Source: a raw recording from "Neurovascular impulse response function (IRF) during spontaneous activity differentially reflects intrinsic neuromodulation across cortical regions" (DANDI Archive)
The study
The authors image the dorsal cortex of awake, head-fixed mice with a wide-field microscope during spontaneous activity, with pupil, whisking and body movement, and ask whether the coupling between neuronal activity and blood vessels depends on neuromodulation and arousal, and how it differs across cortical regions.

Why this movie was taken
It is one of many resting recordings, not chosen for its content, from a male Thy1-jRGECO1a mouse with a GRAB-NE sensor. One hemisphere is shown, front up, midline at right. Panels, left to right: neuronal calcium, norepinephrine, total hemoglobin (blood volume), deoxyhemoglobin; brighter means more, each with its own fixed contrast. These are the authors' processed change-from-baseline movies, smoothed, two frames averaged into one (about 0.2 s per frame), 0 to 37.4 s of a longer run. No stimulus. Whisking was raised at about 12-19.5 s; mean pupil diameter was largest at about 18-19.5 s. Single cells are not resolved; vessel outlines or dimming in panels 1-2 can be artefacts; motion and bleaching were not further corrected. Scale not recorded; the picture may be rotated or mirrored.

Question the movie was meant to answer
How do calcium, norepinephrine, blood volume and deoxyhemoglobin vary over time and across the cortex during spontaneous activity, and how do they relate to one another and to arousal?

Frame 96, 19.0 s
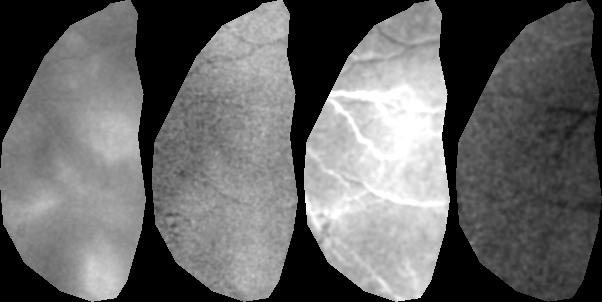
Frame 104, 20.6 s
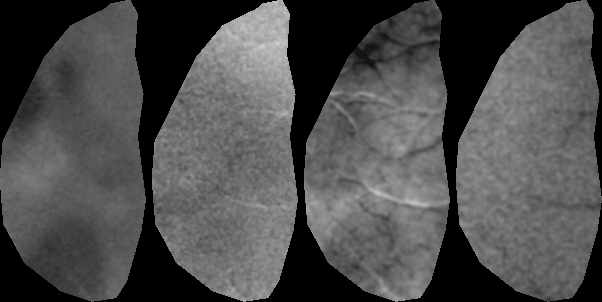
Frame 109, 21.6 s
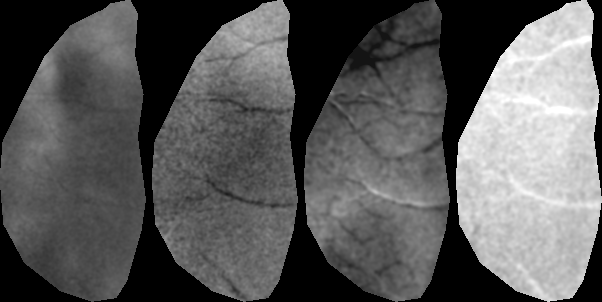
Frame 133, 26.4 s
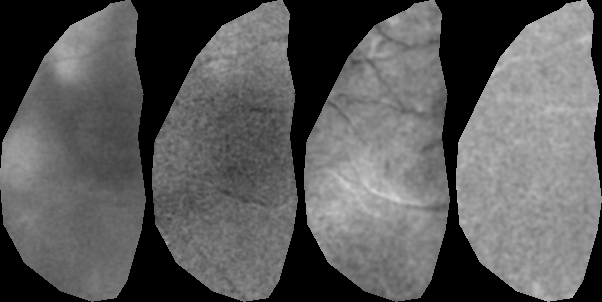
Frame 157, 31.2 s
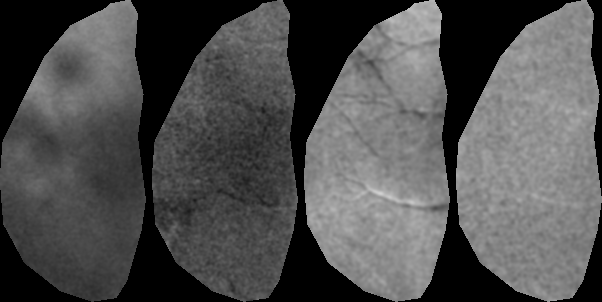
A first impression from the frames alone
Two modes of filling: artery-led in sustained arousal, tissue-led after the brief ignition. Seen: at 18.0-19.2 s lateral branches, probably arteries, rise far above the surrounding tissue. At 32.6-33.0 s tissue fills strongly and broadly, including the front, yet the same branches do not stand out and several frontal and middle vessels remain darker than tissue. Known: pial arterioles usually dilate during functional hyperemia. Inference: brief activation may recruit mainly penetrating or capillary-level volume, while sustained arousal also recruits upstream pial arteries. Duration, arousal level and norepinephrine all differ, so the cause is open.

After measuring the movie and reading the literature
Surface arteries stand out without sustained arousal
In this recording surface arteries fill far above the tissue during one long aroused bout and not detectably more than veins after one brief burst, but in another recording of the same mouse they stand out after brief bursts with a small, steady pupil, so neither long activity nor high arousal is needed, and what sets the difference is unknown.

Pial arteries on the cortical surface feed the vessels in the tissue. The first reader saw these branches blaze in a long whisking bout but not after a brief burst, and proposed two modes of filling.

What came out against that idea first: in the other clip of the same mouse, with a small, steady pupil, the same branches rose more than veins in 4 of 4 brief fillings, clearly in 3 (0.73-0.89 vs -0.15 to 0.20 uM). Their calcium rises were no larger than the brief event here, except one slightly larger peak. So neither sustained activity nor high arousal is required. Across 25 fillings in four clips of three mice, the artery-to-tissue ratio tracked neither pupil (0.11) nor duration (0.12).

What is seen in this clip stands. At 18.0-19.2 s, 5 of 5 lateral branches, probably arteries, exceed their surroundings by 0.6-2.6 uM; at 32.4-33.0 s by -0.2 to +0.2, while tissue rises 1-2 uM. The branches do rise slightly in the brief event, but only 1 of 5 beyond quiet fluctuations and no more than the presumed veins; artery-minus-vein change is +0.06, against +0.40 in the bout's opening burst and +1.27 late. One bout and one burst cannot separate duration, calcium and arousal.

Artery excess follows calcium by about a second in 4 of 4 measurable clips, better than every circular shift, and a filter fitted before 30 s predicts the brief event. I take this as the best description within a clip, at about 45%. It is not complete. Quiet periods predict 0.13-0.22 uM for the bout against 1.33. Similar calcium rises gave 0.23 uM here and 0.75-0.89 in the other clip. The ratio's link to calcium (0.75) disappears among large fillings (0.13, n=15). Starting vascular tone is a plausible missing factor, untested.

Tissue volume falls at 15.6-17 s while calcium and the norepinephrine signal are near peak. The record claims norepinephrine-linked constriction, but the artery signal falls too, less strongly; it is one event, and this channel mirrors blood volume in 5 of 5 other clips.

Processing could shape, but probably did not create, the contrast. Clipping shrinks it. Ring subtraction inflates excess when tissue falls, as at 15.6-17 s, but not at 18-19.2 s when tissue is high. Averaging and smoothing act on both events alike. The baseline correction sets standing vessel offsets. The short excerpt could make an ordinary spread of events look like two kinds.

Nearest opened paper: PMC11931294. New here is only the varying arterial share between spontaneous fillings. Capillary recruitment is unresolved.

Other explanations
1. Two modes set by duration or arousal, as proposed (about 10%). For: brief +0.06 vs late bout +1.27 artery-minus-vein; pupil alone explains 68% of excess in this clip (calcium 82%) and rho with pupil is 0.79 in rec_16124042. Against: rec_16123996, pupil 0.31-0.36, artery vs vein rise 0.89/0.20, 0.73/0.17, 0.75/-0.15, 0.45/0.24 after calcium rises with small integrals (0.3-2.3 %s, vs 3.3 for the brief event here). Ratio vs pupil over 25 events 0.11; vs duration 0.12.
2. Starting vascular tone or arousal background sets arterial gain (about 25%, untested). For: equal calcium, different arterial and tissue gain in the two clips of one mouse (tissue 1.37 vs 2.2-2.4); pupil background is higher here.
3. Norepinephrine-linked constriction lowers tissue and so raises excess (about 15% as a main cause). For: rings fall from 1.3 to about -0.4 at 15.6-17 s near peak calcium and norepinephrine signal. Against: one event; absolute artery signal also falls, 1.5 to 0.3; by 19 s tissue fills too; the norepinephrine channel mirrors tissue HbT at zero lag in 5 of 5 other clips (r -0.67 to -0.91).
4. Brief filling is partly systemic, shared by veins and tissue (about 20%, may coexist). For: veins rise with arteries at 32.6 s. Against: calcium burst precedes it.
5. Motion or clipping (under 5%).

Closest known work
PMC11931294 (passages read), the nearest: awake mice, HbT in pial artery, vein and parenchyma; HbT rise correlates with locomotion size in artery and veins and is described as driven by pial arteries. Same: vessel-by-vessel HbT graded with event. Differs: locomotion, no calcium. Left as new: artery-specific excess differing between spontaneous fillings of similar calcium rise in one mouse.
PMC7556878 (passages read): pial arterioles dilate during locomotion under local neuronal control and stay dilated; blood volume grows with bout duration. Differs: two-photon diameter, no artery/tissue comparison of spontaneous bursts.
PMC13624313 (passages read): brief vs prolonged forepaw stimulation, pial and penetrating vessels; anesthetized, evoked.
PMC11177117 (passages read): widefield method with two fluorescence and two reflectance channels.
PMC7481125, PMC7935492: abstracts only; upstream spread of dilation to pial arteries.

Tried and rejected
Fixed artery/tissue ratio in this clip: predicts 0.09 at 18-19.2 s, observed 1.33. My earlier reading, that arteries detectably join the brief event, is withdrawn: veins rise equally. My earlier rule that calcium size sets the artery/tissue ratio is withdrawn: it fails for large fillings and between clips. Trough-to-peak ratio at 19 s (0.06-0.09) understates arteries because the trough is mid-bout. In rec_16123996 tissue explains excess slightly better than calcium (R2 0.86 vs 0.78). Automatic artery mask failed in rec_16124017. Not testable here: diameters, capillaries, whole runs, unclipped data.

